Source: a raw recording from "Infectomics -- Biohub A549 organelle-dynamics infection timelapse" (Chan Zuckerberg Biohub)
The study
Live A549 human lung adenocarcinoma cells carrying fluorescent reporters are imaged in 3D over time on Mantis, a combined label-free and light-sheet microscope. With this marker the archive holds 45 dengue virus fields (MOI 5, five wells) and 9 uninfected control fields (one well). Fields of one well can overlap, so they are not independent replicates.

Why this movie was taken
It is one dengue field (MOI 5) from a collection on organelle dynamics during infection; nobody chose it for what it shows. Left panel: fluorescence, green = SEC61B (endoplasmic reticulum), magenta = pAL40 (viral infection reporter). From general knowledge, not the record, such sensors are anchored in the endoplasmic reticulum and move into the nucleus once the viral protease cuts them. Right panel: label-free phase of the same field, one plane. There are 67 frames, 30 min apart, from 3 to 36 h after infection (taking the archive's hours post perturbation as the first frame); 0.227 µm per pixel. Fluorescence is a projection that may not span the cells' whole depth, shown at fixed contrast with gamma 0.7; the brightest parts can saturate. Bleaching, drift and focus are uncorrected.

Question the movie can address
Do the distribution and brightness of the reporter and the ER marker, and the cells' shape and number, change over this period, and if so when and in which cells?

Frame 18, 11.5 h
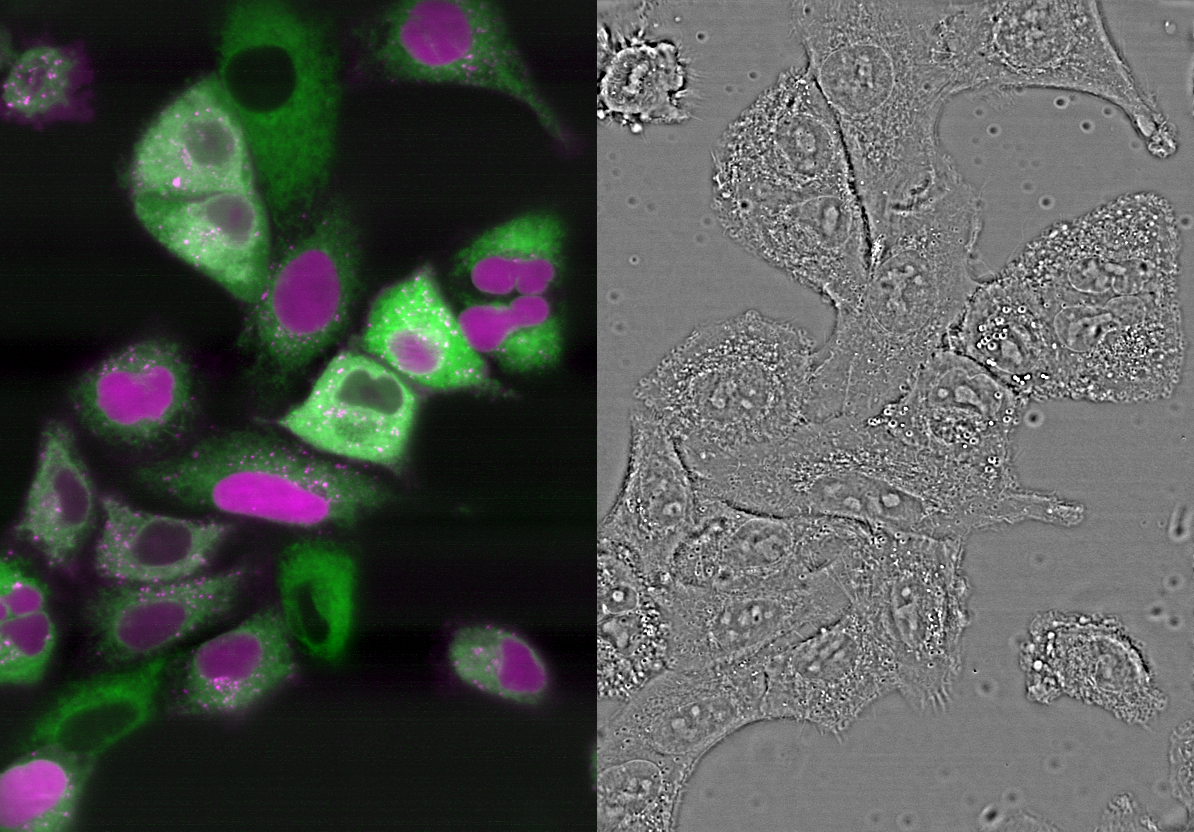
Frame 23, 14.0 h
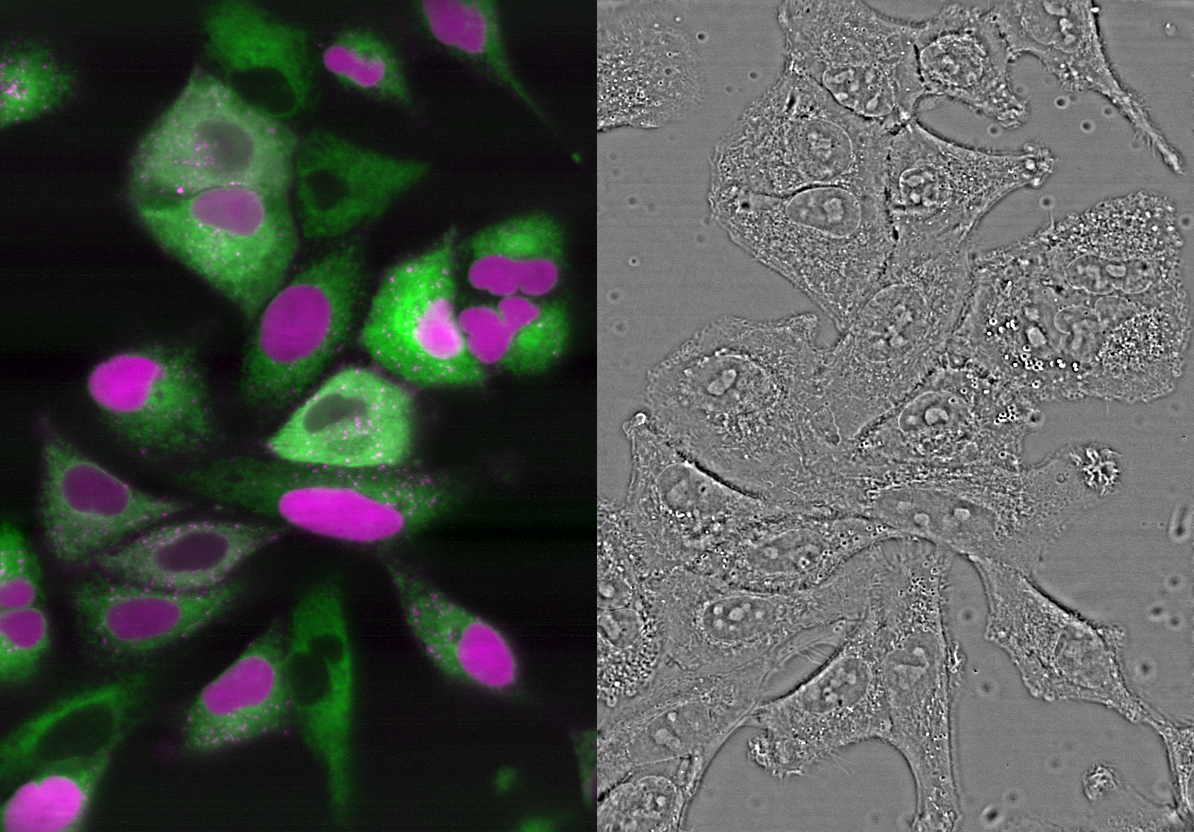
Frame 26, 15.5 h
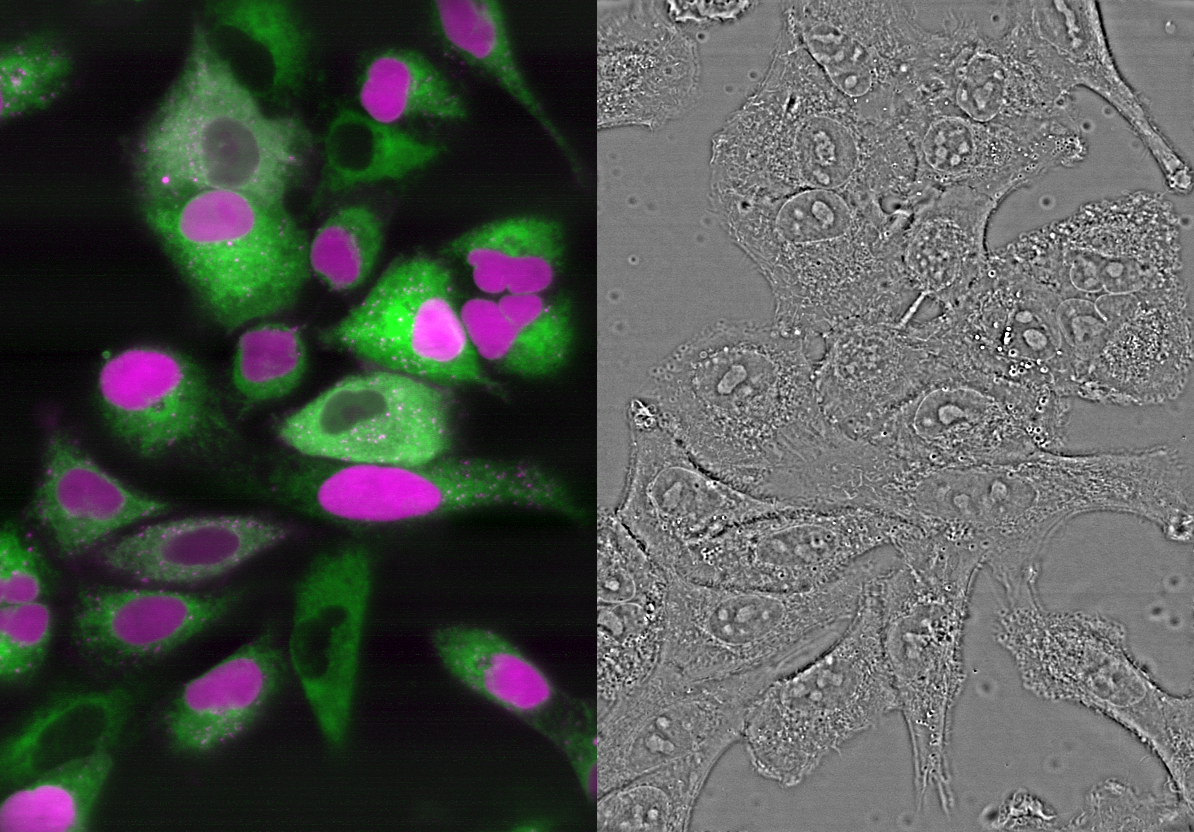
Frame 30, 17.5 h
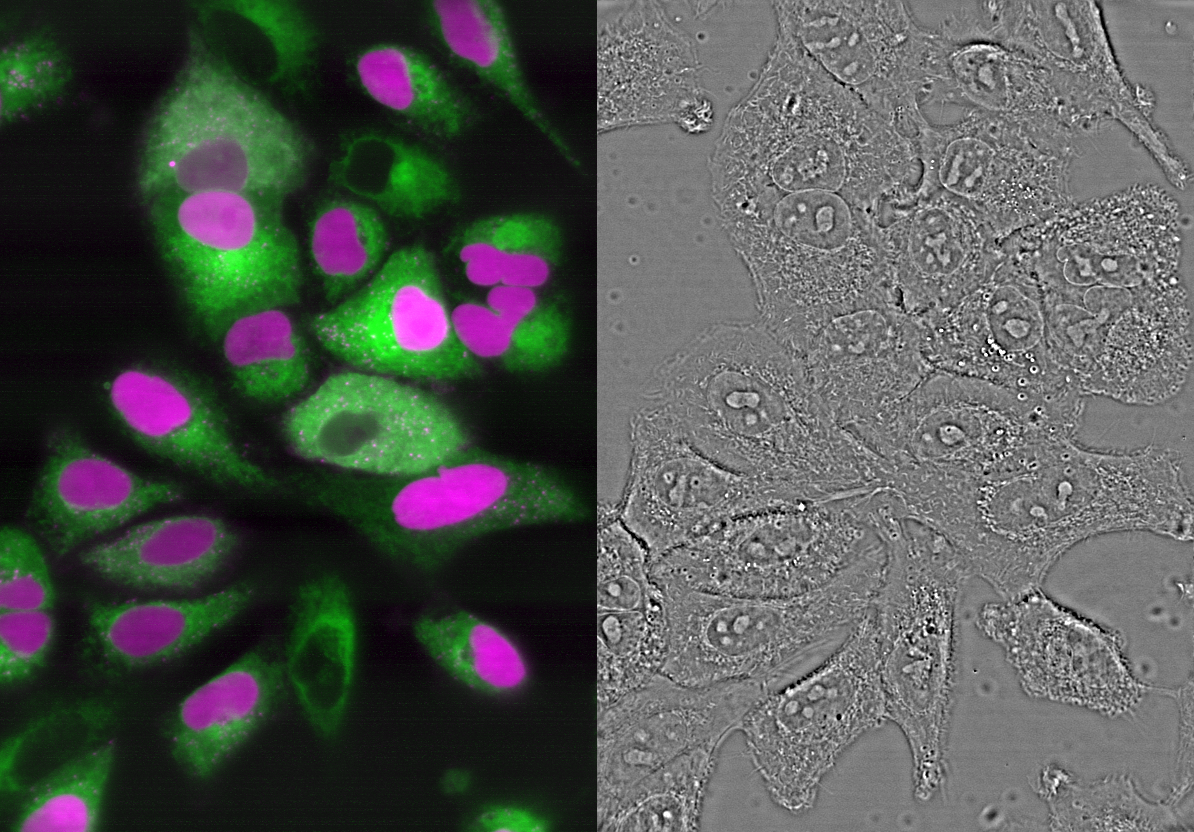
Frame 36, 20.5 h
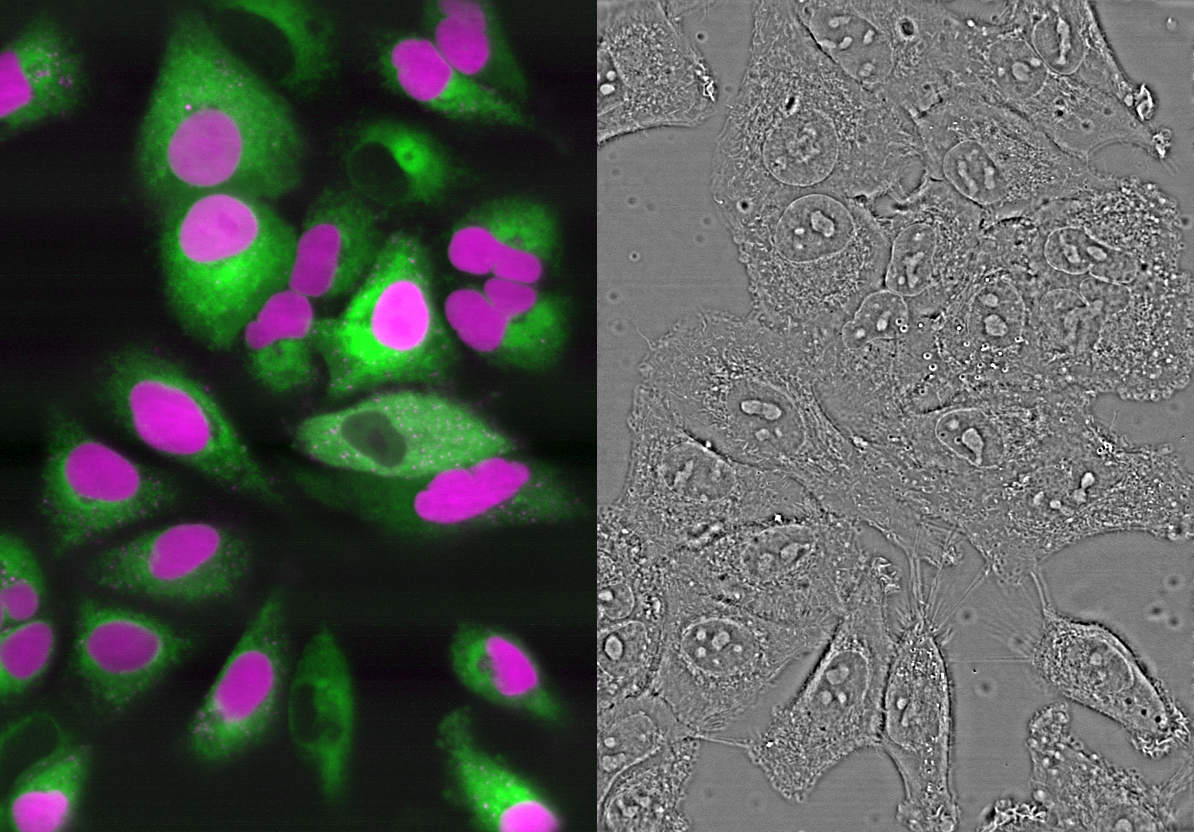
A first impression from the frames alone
Cells activated soon after birth do not divide again, while later-activating cells of nearly the same age do. Seen: the two sister pairs whose nuclei fill earliest (about 8.5-10.5 h) show no division by 36 h, at least 28.5 h after birth. Among the four lagging daughters, two divide at about 28-30 h and a third rounds at about 33 h. The SEC61B-only daughter born by 3.5 h divides at about 31 h. The notes say activation does not block mitosis, but they pool cells activated at different ages. Cells that divided after activation, such as the central cell at 15 h and the bright pair's member at 27 h, were born before the movie and may have been further through the cycle when protease appeared. Inference: high viral load or protease activity early in G1 may delay or arrest the cycle, while cells past a commitment point carry on. Caution: the early group is only two sister pairs, relatives share cycle length, and growing density could slow cycling.

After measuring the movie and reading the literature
Do early dengue-activated daughter cells stop dividing?
In dengue-treated lung cells, 8 of 9 daughters whose infection sensor filled the nucleus within 4 hours of birth were not seen to divide again, but one clearly did, 5 of 12 later ones also did not, and nuclear size, lineage or viral load could explain the trend.

The first reader saw that two sister pairs whose nuclei filled earliest with the dengue protease reporter never divided again, while later-filling daughters of similar age did. Two limits come first. The dataset has no cycle-phase marker, so arrest in G1 cannot be tested; and the strict rule fails in another well.

In the main field 0 of 4 early-filled daughters divided. C1 and C2 (born 6.5 h) and R1 and R2 (born about 7.25 h) reach a nuclear/perinuclear ratio of 1.5 at about 10.5 and 9.5 h and are undivided at 36 h. Three of 4 later-filled daughters entered mitosis: D1 and D2 at 28-29 h, D3 at 33 h with about 2 h spent round. Against the reading, D4, D3's sister by the midbody in phase, filled later and did not divide, and a daughter without visible reporter went about 29.5 h undivided. Two pairs against two gives p=0.33. The early pairs also have nuclei 1.3-1.9 times larger, and R nuclei are lobed straight after mitosis.

In B4, two further pairs filled 2-3 h after birth and none of the four cells divided, whereas one member of each later-filling pair did. In A3, S2a filled by age about 4 h, yet divided 18 h after birth; S1b filled later and stayed undivided for 33 h. Pooled, 1 of 9 cells filled by age 4 h divided, against 7 of 12 filled later (p=0.09; pairs 1/5 against 5/6, p=0.08). The cut was post hoc.

Eight followed daughters in uninfected fields all divided 15.5-26 h after birth; 8 of 21 followed infected-well daughters did (p=0.003 by cell, only 0.23 by pair). The control pairs were conspicuous ones from one well, and an uninfected binucleate cell stayed undivided for 33 h. Projection could shift ratios and nuclear areas but not create divisions.

Commitment: the observation is real but incomplete. Fewer or later re-divisions in infected wells is the best reading, with early activation as an unproven modifier. Viral load, polyploid or slow lineages, and long cycles cut off at 36 h remain open; one infected cell entered mitosis 30.5 h after birth.

No paper accompanies the record. The nearest paper opened, PMC9640912, shows such reporter filling without a division analysis in the passages read. The decisive step is to follow every birth before 10 h in all 54 fields, with nuclear area at birth as covariate and a cycle-phase reporter.

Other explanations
Percentages are rough and the causes can act together.
1. Large, polyploid or abnormally divided lineages are slow or arrest anyway (about 25%). For: C and R nuclei 1.3-1.9 times D area; R and U nuclei lobed soon after mitosis; uninfected binucleate cell never divides. Against: S2a also has a large nucleus and divided; W nuclei become ordinary and elongated; ploidy not measured.
2. Protease or virus in early G1 arrests or delays the cycle, while cells past a commitment point carry on (the reader's claim; about 15%). For: 8 of 9 early-filled cells undivided, in two wells. Against: S2a divided; D4, S1b and V2 filled later and did not divide; no phase marker.
3. Higher viral load both advances filling and slows the cycle, so age is incidental (about 10%, untested). Against it being simply reporter level: S3a and S3b saturate the nuclear reporter and both divided, though reporter level also reflects expression.
4. Ordinary long cycles cut off at 36 h (about 5%, and contributing to the others): T-low entered mitosis 30.5 h after birth and a SEC61B-only cell went about 29.5 h.
Density: unlikely as main cause, since followed control cells divided while their fields crowded; not measured. Missed division in main: not supported.

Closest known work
Nearest paper opened: PMC9640912 (passages read), a dual reporter for dengue protease and ER in U2OS. Same: nuclear reporter filling in single cells with an ER marker. Differs: passages returned for division, mitosis and cell cycle show no host-cell division analysis; other cell line. What is left as new: only an unproven tendency linking age at filling to re-division (1/9 against 7/12).
Not opened, abstract or its opening only:
PMC5180086: Zika in neural progenitors reduces proliferation, with mitosis abnormalities. Same: flavivirus lowers proliferation. Differs: other virus and cells; no age at activation in what I read.
PMC3360651: RSV matrix protein causes G1 arrest in A549, p53-dependent. Same: virus-linked arrest in this line. Differs: other virus, no lineage.
PMC5850402: live reporter of Zika infection; no cell-cycle result in what I read.
PMC5364389: p21 set in mother G2 and daughter G1 decides arrest; supports sister-shared arrest as a rival.
Eight searches found no lineage-resolved dengue test; they match open PMC titles and abstracts only.

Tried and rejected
Automatic red-threshold nuclear segmentation failed before filling, because perinuclear puncta merge with nuclei; tracks were seeded by hand and followed on dark-in-green nuclei, overlays checked; misplaced points near birth (D2, D3, D4, R2, V2) not used. S2a lies near the image edge, so its ratio is less exact (1.2 at age about 2.5 h, 1.1 at 3.5 h, 1.9 at 4.5 h); its division is unambiguous. Well A4 too dense to track. B2 not opened because of missing frames. Controls leaving the field (second bright pair in A2_002000), or born late, were censored, not counted. S2a's sister leaves the frame and was not counted. A3's large cell that ended with two nuclei in one body, and bottom-edge daughters, were left out. SEC61B-only cells are outside the 21, since their infection cannot be read; a B4 SEC61B-only daughter pair born about 9.5 h showed no division to 36 h in the montage, another observation against a reporter-specific arrest.

